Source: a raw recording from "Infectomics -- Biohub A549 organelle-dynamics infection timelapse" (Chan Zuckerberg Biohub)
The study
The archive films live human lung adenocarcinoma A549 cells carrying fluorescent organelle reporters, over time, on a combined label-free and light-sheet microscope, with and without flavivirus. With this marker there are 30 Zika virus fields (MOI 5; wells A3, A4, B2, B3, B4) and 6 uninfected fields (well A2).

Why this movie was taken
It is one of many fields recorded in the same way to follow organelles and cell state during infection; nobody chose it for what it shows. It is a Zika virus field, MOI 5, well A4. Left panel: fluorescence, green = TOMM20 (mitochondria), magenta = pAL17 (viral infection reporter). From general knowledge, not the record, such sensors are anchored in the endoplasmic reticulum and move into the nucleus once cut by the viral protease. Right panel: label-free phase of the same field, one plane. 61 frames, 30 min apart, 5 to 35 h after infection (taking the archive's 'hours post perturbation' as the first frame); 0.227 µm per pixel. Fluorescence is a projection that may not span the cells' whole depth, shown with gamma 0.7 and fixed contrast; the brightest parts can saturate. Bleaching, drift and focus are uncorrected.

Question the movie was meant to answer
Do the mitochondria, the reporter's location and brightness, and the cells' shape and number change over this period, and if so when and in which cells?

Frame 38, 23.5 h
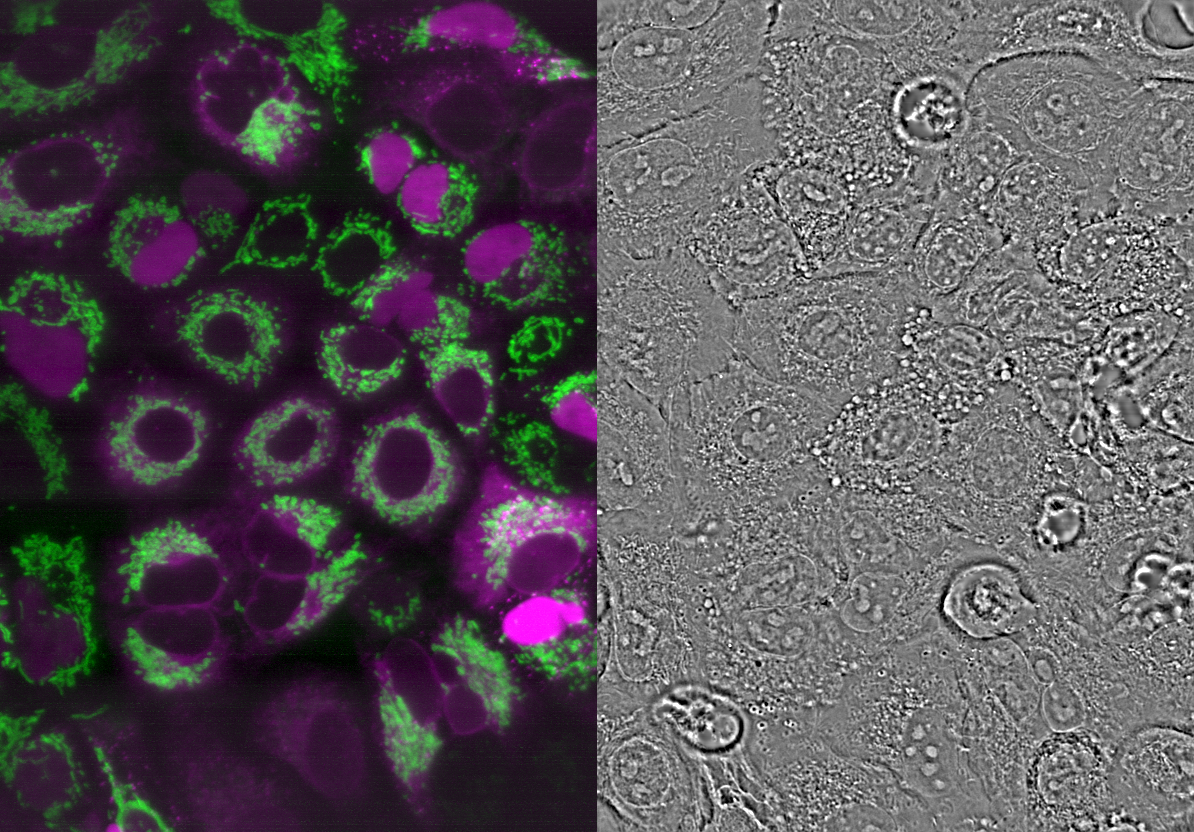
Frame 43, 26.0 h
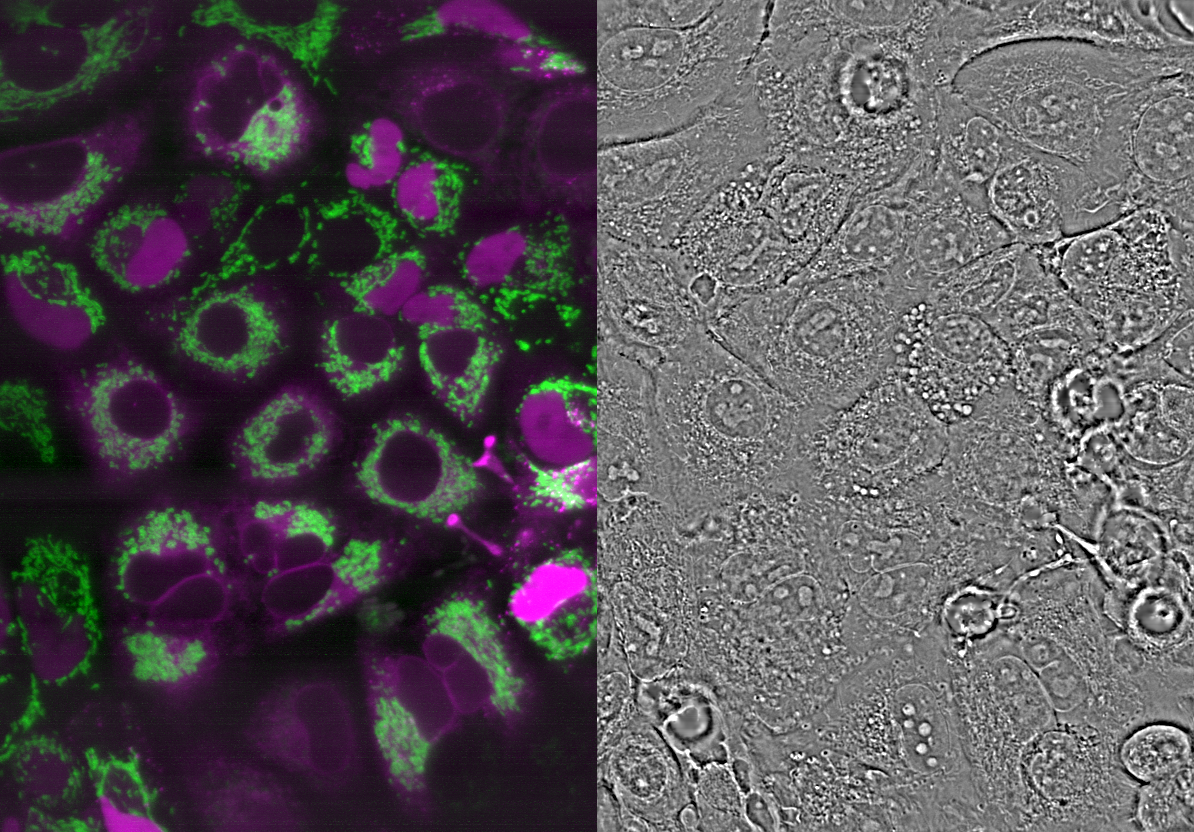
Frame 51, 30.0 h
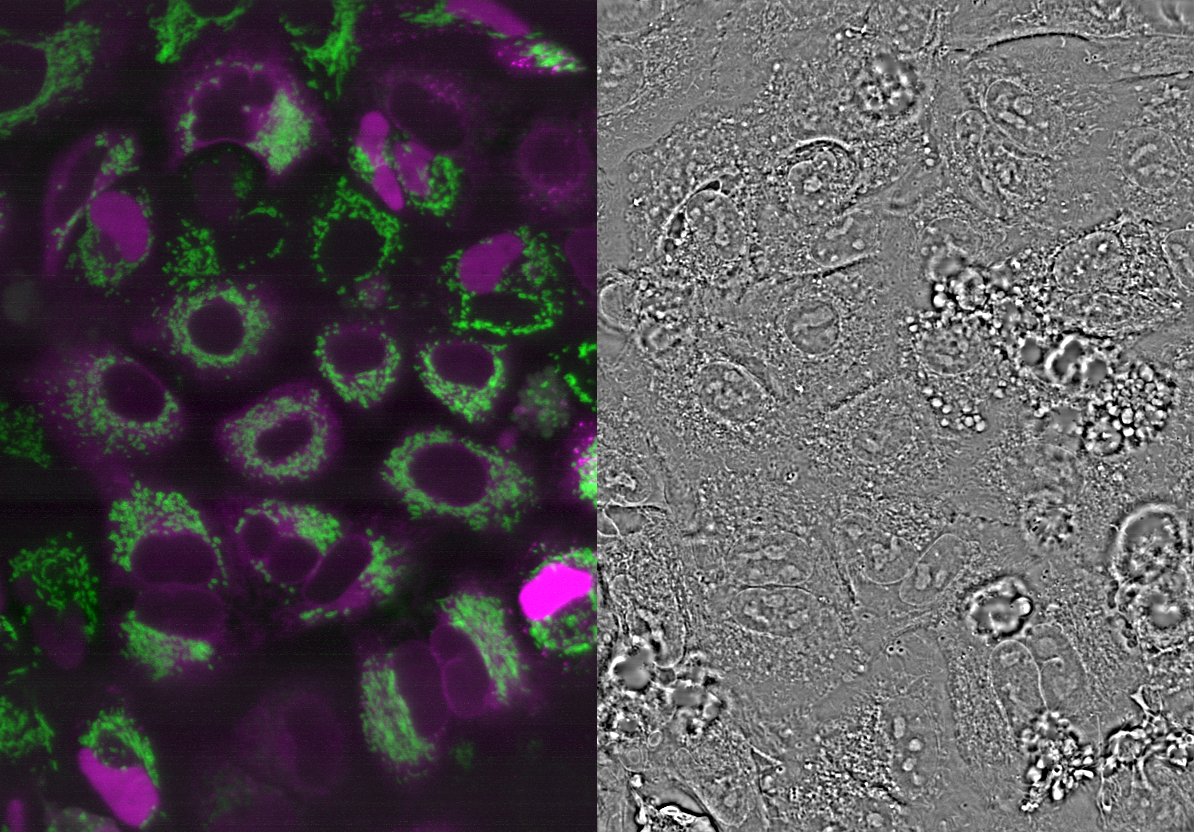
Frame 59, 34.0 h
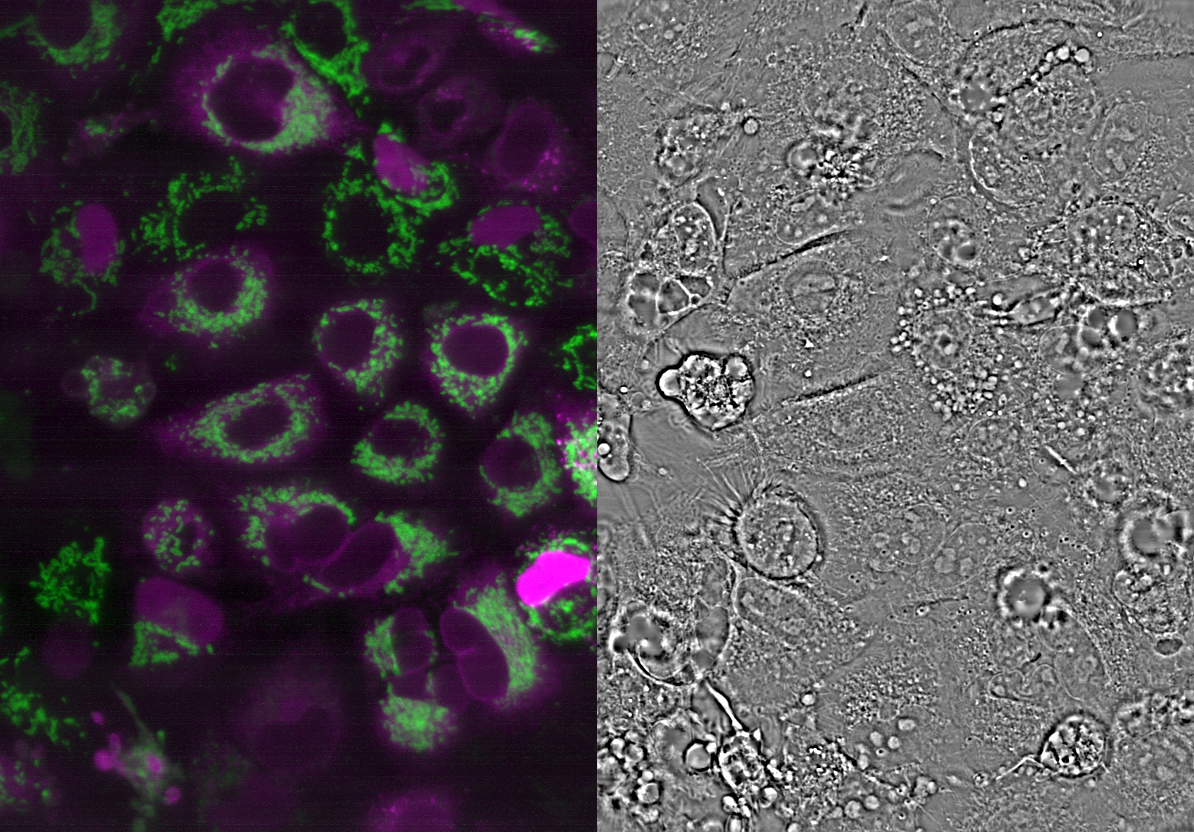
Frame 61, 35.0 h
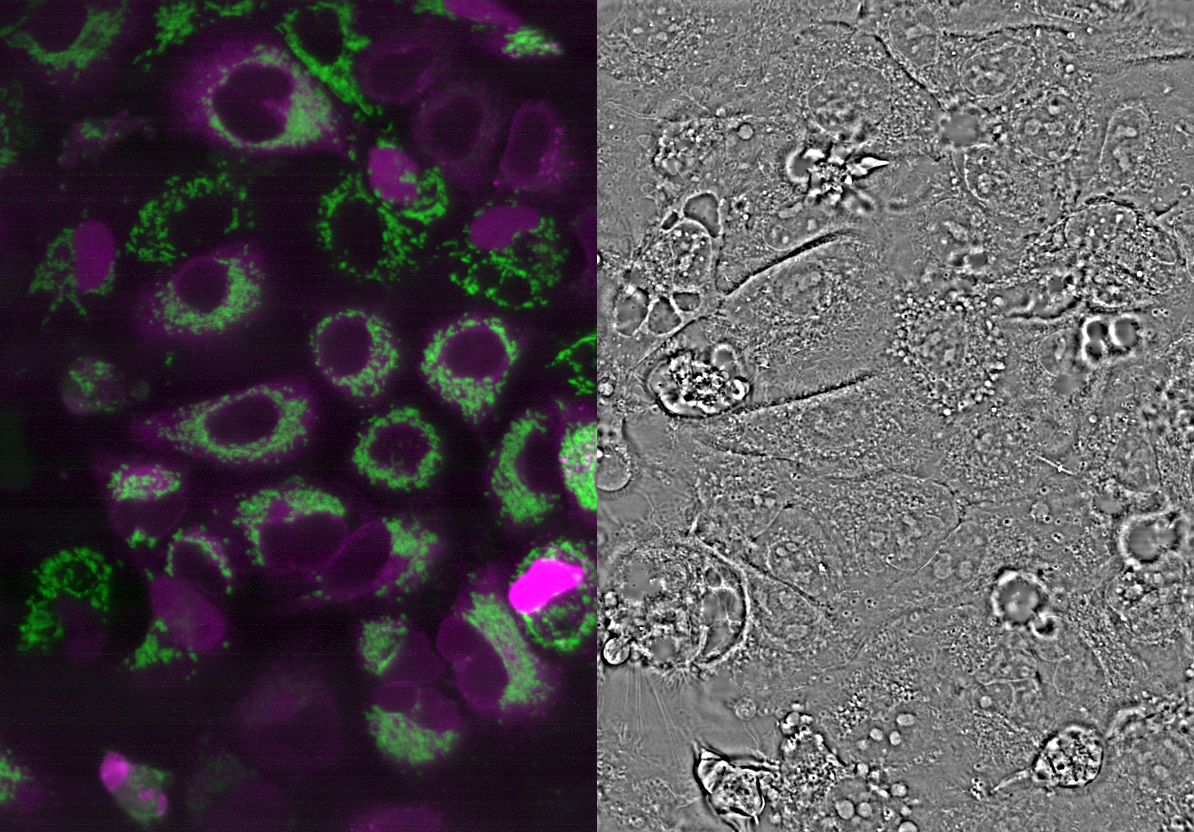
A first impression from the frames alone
A long-surviving cell with nuclear pAL17 seems to fill with large rounded compartments. Seen: this cell keeps a filled nucleus and some mitochondria to 35 h. In phase its position first shows dark crescent cavities (about 28 to 30 h), then several large, sharply bounded round compartments (about 31.5 to 35 h). Known: Zika is reported to cause massive cytoplasmic vacuolation with paraptosis-like death in other cell types. Inference: this cell may be taking a slow, vacuolating route while neighbours die by abrupt blebbing, so two cytopathic programmes could coexist in one layer. Caution: a neighbour dies next to it by 31.5 h, so some compartments may be corpse blebs lying on top.

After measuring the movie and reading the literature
Clear pockets form around Zika-infected lung cells
Large clear pockets do appear beside one long-surviving infected lung cell, but whether they lie inside or outside the cell could not be tested, and of five such cells found in three infected fields one lost its pockets and lived, one died and three still had them at the end.

The test that would decide this, whether the compartments lie inside the cell in depth, could not be run, and my automatic detectors failed on known positives. What follows is by eye, with measurements where stated.

A viral protease sensor fills the nucleus of this cell from about 12.5-13.5 h, and its descent from the lower daughter of the 6.5 h division holds up. It is alive at 35 h. The first reader's sight of large compartments is correct: dark rimmed pockets open from 27.5 h along the border with a neighbour, shrink at 30 h, and a second set forms below from 31 h. At 34-35 h at least four are sharply bounded; three measured 23-47 µm2.

That the cell is filling with vacuoles is not shown. In overlay the compartments lie at or beyond the mitochondrial field. At 34-35 h their interiors are mostly near a neighbour's signal, but at 33.5 h green inside (20-23) exceeded the neighbour's (16.5), and mitochondria run in some walls, both of which count against simple empty spaces. The lower set sits where a neighbour lost its mitochondria at 26.5-27 h; a second neighbour died above at 31.5 h. The first reader's caution about corpses was justified.

Similar pockets were found in 5 cells in 3 of 4 Zika fields: this one, two in B2 and two in B4 with only faint reporter. In one B2 cell they were gone by 30-31 h and the cell was intact at 35 h; the other fragmented at 33.5 h; the remaining three still had them at the end. A3 has no clear equal, and two uninfected fields, both from well A2, show none at the late frames viewed. I did not count the nuclear-reporter cells without pockets, so no link to infection is established.

Projection matters. Fluorescence is a projection that may miss part of the depth and phase is one plane, so a pocket above or below the cell can look beside or within it. Phase filtering removes slow changes and can sharpen rims, so dark interiors do not prove fluid. Persistence and the match of nuclear outlines argue against a pure artefact.

I put pockets around a retracting body at about 50%, intracellular vacuoles 30%, corpse material 15%, artefact 5%. One reversal does not exclude vacuoles, and the mixed endings do not support two death programmes. The nearest paper opened, PMC9555206, reports Zika vacuoles in neural progenitors and cites them in other cells; A549 death is described mainly as apoptosis. What is left as new is only the live A549 course, including one reversal.

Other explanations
1. True intracellular vacuolation (swollen ER, endosomes or macropinosomes), possibly paraptosis-like: about 30%. For: convex rimmed shape, mitochondria in walls, nuclear pAL17, none seen in 2 uninfected fields. Against: peripheral place, start at a cell border, loss in 1 of 5 cells. None of this excludes it: vacuoles can be peripheral and can resolve. Paraptosis is not shown, since the target is alive at 35 h.
2. Blebs or ghost of dead neighbours above or below the cell: about 15%. For: the lower set occupies the place of the cell lost at 26.5-27 h, whose green haze lasted for hours; green 20-23 inside at 33.5 h; another death above at 31.5 h. Against: the first, upper pockets precede that second death; interiors at 34-35 h are mostly at neighbour level; smooth interiors unlike corpses.
3. Focus, phase reconstruction or overlay artefact: about 5%. Against: persistence over frames, and the reporter nucleus outline matches the phase nucleus.
Two coexisting cytopathic programmes: not supported. Of the 2 B2 cells with pockets one fragmented and one survived; no death marker was available.

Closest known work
Nearest opened: PMC9555206 (opened at passages): vacuoles in Zika-infected neural progenitors by electron microscopy, and it summarises massive cytoplasmic vacuolation with paraptosis-like death in Zika-infected HeLa cells, fibroblasts and astrocytes. Same: clear compartments in Zika-infected cells. Differs: other cells, fixed, membrane-bounded by EM. What is left as new: only a live A549 course with peripheral pockets, lost again in 1 of 5 cells.
Monel et al. 2017 (PMC5470047), the primary report: tried, not in the open collection, known only through citing papers.
PMC6971992 (opened at passages): review; vacuoles are ER-derived and a pan-caspase inhibitor did not affect vacuolation. No peripheral pockets in the passages read.
PMC7508361 (opened at passages): Zika-infected myoblasts with caspase-independent vacuolation; fixed, other cell type.
PMC8835863 (opened at passages): review; A549 cells die by mitochondrial apoptosis at about 48 h; paraptosis reported in other work.
PMC13288479 (opened at passages): in Zika-infected A549, replication vesicles cluster at one side of the nucleus and death is delayed; a lead for this cell's kidney-shaped nucleus and ringed area, no pockets in passages read.
PMC9944300 (opened at passages): giant vacuoles as inward blebs in endothelium; mechanical analogue, no virus.
PMC7349056 (opened at passages): Zika in A549 knockouts; passages read do not describe vacuoles.

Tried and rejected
Two automatic compartment detectors. The first recovered only some compartments in the target cell; the second gave almost no hits even on obvious positives in main, B2 and B4, so its zeros in controls count for nothing. Automatic backward tracking failed before about frame 19 and at frame 52; replaced by eye. Loss of mitochondrial area and nuclear brightness not read as biology, because bleaching is uncorrected; nuclear shrinkage is likewise not relied on. A3's large vacuole holding a corpse-like body is a different structure and was not counted. Tests needed and not run: z-stack position, membrane/ER/dextran label, death marker, blinded rate in nuclear-reporter against other cells, and uninfected wells other than A2.

